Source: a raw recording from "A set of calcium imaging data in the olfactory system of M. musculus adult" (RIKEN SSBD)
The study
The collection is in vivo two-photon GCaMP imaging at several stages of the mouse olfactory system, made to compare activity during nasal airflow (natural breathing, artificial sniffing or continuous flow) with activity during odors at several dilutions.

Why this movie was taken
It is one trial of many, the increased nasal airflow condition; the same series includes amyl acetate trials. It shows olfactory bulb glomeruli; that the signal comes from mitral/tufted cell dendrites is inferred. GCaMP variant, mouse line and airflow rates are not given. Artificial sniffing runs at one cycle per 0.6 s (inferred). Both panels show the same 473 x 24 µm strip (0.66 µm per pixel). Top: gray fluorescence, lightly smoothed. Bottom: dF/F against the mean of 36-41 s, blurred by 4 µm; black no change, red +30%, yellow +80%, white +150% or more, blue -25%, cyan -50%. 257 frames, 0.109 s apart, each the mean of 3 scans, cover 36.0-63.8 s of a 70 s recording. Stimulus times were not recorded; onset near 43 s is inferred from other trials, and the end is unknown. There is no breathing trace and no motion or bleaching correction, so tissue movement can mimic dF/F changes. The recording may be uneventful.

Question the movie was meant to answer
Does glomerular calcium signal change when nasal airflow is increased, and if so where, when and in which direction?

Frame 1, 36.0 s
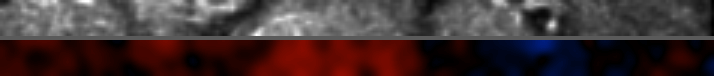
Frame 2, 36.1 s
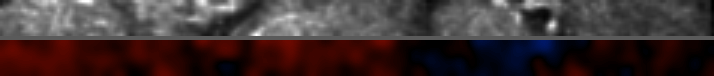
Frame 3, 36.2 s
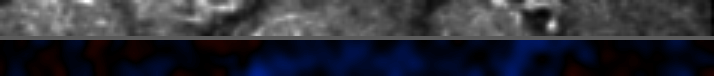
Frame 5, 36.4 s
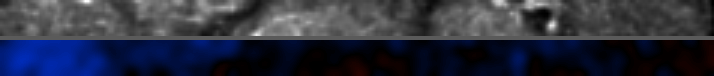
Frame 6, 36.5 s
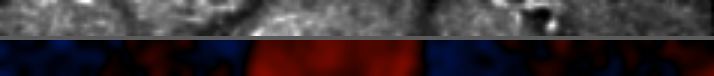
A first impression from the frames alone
The glomerulus with a strong resting sniff rhythm barely responds to the flow step, while its weakly modulated neighbour responds most. Seen: before 43 s the central domain swings about 10-13% around its mean with every sniff, and the patch swings more weakly. At the inferred flow step the patch rises to about 64%, while the central cycle average gains only about 4% and its swing stays near 12%. Resting sniff coupling therefore does not predict flow gain here. The far end swings strongly and also responds (about 30%), so this is a dissociation between domains and not a strict inverse rule. Inference: receptor neurons feeding the centre may already be saturated by resting flow, those feeding the patch may have a higher pressure threshold, or added excitation in the centre may be cancelled by inhibition. Receptor-specific sensitivity to an odor contaminant in the air stream would look the same.

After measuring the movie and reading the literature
Strong sniff rhythm, weak response to more airflow
In one trial, the patch of mouse olfactory bulb that pulsed most strongly with each artificial sniff hardly brightened when nasal airflow was apparently increased, while its somewhat less strongly pulsing neighbour brightened most.

Tests the claim needs but that could not be run: a second airflow trial, graded or filtered air, and imaging of receptor axons. This is one trial, and the exception is mainly one domain of seven regions.

Mitral/tufted dendrites (inferred) in olfactory bulb glomeruli brighten with each artificial sniff. The question is whether a glomerulus that follows the resting sniff strongly also responds most when flow is raised. Here it does not. Before 43 s the central domain swings by 11.5% around its mean, the far end by 11.0% and the patch between them by 7.2%; the odor trial of the same field repeats these values. At the inferred flow step the patch's cycle mean rises by 46 points, the far end's by 20 and the centre's by 4. Every centre column gains less than every patch column. The centre's rise still exceeds every sham step. Its swing and phase stay put while the patch's swing nearly doubles. Gain divided by own resting swing, which removes detector offset, is 0.38, 1.77 and 6.36 for centre, far end and patch.

Several results narrow the claim. Outside the centre, gain does rise with resting swing (rho 0.76-0.90 in four tilings, against 0.18-0.25 with the centre). The far end swings as strongly as the centre and still gains. The patch is not weakly modulated, and is the brightest part of a domain 75-80 µm wide, over which the contrast survives, 38 against 4. The centre falls by 7 at the inferred offset near 55.5 s, so it is not indifferent, although some of that loss persists and may be drift.

Processing is an unlikely source: averaging, blur and baseline are the same for all domains, and movement at onset is about 0.2 µm. The strip shows only part of the far-end domain.

What is seen is unequal flow gain. The cause is untested. Each glomerulus probably has its own airflow response curve; weakly modulated regions raise their swing and strongly modulated ones do not, a compressive trend. Saturated input, balancing inhibition, different receptor sensitivity and a contaminant other than amyl acetate all remain open. The centre's higher mean in the odor trial argues against a saturated indicator.

The record links no paper and the likely source, Iwata and colleagues 2017, was not readable. The nearest paper opened, PMC12506969, cites it for increased flow enhancing amplitudes in several glomeruli without altering phase. In rats only some mitral cells are air-sensitive and the slow rhythm does not grow with flow. Unequal gain is therefore ordinary; only the comparison with resting swing was not found in papers opened.

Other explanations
1. Saturated receptor neurons or a compressive circuit in the centre, about 30%. For: unchanged swing and phase, compressive trend. Against: the far end gains 20% with an equal resting swing.
2. Inhibition cancelling added excitation in the centre, about 20%. For: offset drop larger than onset gain (ratio 1.6); region R1 dips about 4% at onset. Against: no inhibitory or input recording, no clear early transient in the centre, and drift may inflate the drop.
3. Different receptor sensitivity or threshold without saturation, about 20%. For: steep patch response. Against: the patch is sniff-locked at rest, so its threshold is not above resting flow.
4. Odor contaminant in the stronger air stream, about 15%. For: the patch response adapts from +47 to +8%; filtering unknown. Against: amyl acetate carry-over is unlikely, as its pattern differs (far end -26, patch -8). Other contaminants remain.
5. Imaging or processing artefact, about 3%. Averaging three scans gives 5.5 samples per cycle, which slightly reduces every domain's swing equally and cannot create a difference in mean gain. The 36-41 s baseline and 4 µm blur apply to all domains. The excerpt ends before 70 s, which limits the recovery record but not the onset. Motion is about 0.2 µm at onset.
6. Unresolved, about 12%, including a trial-to-trial accident. As an added contributor, stray light from the far end may supply part of the patch's rhythm (phases -19 and -25 deg); that would strengthen the dissociation.

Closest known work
NEAREST OPENED: PMC12506969 (passages). Same: cites increased flow raising amplitude in several glomeruli with unchanged phase. Left as new: only the side-by-side comparison of resting sniff amplitude with flow gain, in one domain of one trial.
PMC3027679 (opened): rat, deodorized air. 27% of 45 mitral cells were air-sensitive; raising flow changed the pattern of 55.6% of 36 cells with no significant change in mean rate from basal, and the slow field rhythm did not grow. Same: mixed flow sensitivity and a rhythm that need not grow with flow. Differs: single cells and field potentials; no amplitude-gain comparison found.
PMC13116878 (opened): uneven basal glomerular activity partly driven by airflow; reviews glomerulus-specific airflow amplitudes. Differs: no flow step.
PMC6306510 (opened, passages): odor-free mitral/tufted activity varies with inhalation duration. Differs: sniff speed, whole-cell.
PMC6597857 (opened, passages): clean-air inhalation excites 9.5% of superficial tufted cells and suppresses some. Differs: no flow change.
PMC7378796 (opened, passages): variable sniff-locking. Differs: no flow step.
PMC3398873 (opened, passages): flow and frequency effects on odor maps; no odor-free flow result in passages seen.
PMC4299258 and PMC6596515 (not available): receptor mechanosensitivity; airflow activity patterns in the bulb. The second could contain the comparison.

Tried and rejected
Motion or focus artefact: rejected, onset shift at most 0.3 px. Detector offset or display scaling: rejected, gain/amplitude ratio agrees in both channels. Chance fluctuation in the centre: rejected, 4.8 vs sham maximum 2.3. Patch as a separate small glomerulus: not supported, part of a 75-80 µm domain. Choice of regions: contrast holds in every column and the rank pattern in four tilings. Change of sniff rate at the step: rejected, 1.664 Hz before and after. Inverse rule across the strip: rejected; amplitude and gain correlate positively outside the centre. Amyl acetate carry-over: unlikely, pattern differs. A fully indifferent centre: not supported, it drops at the offset.

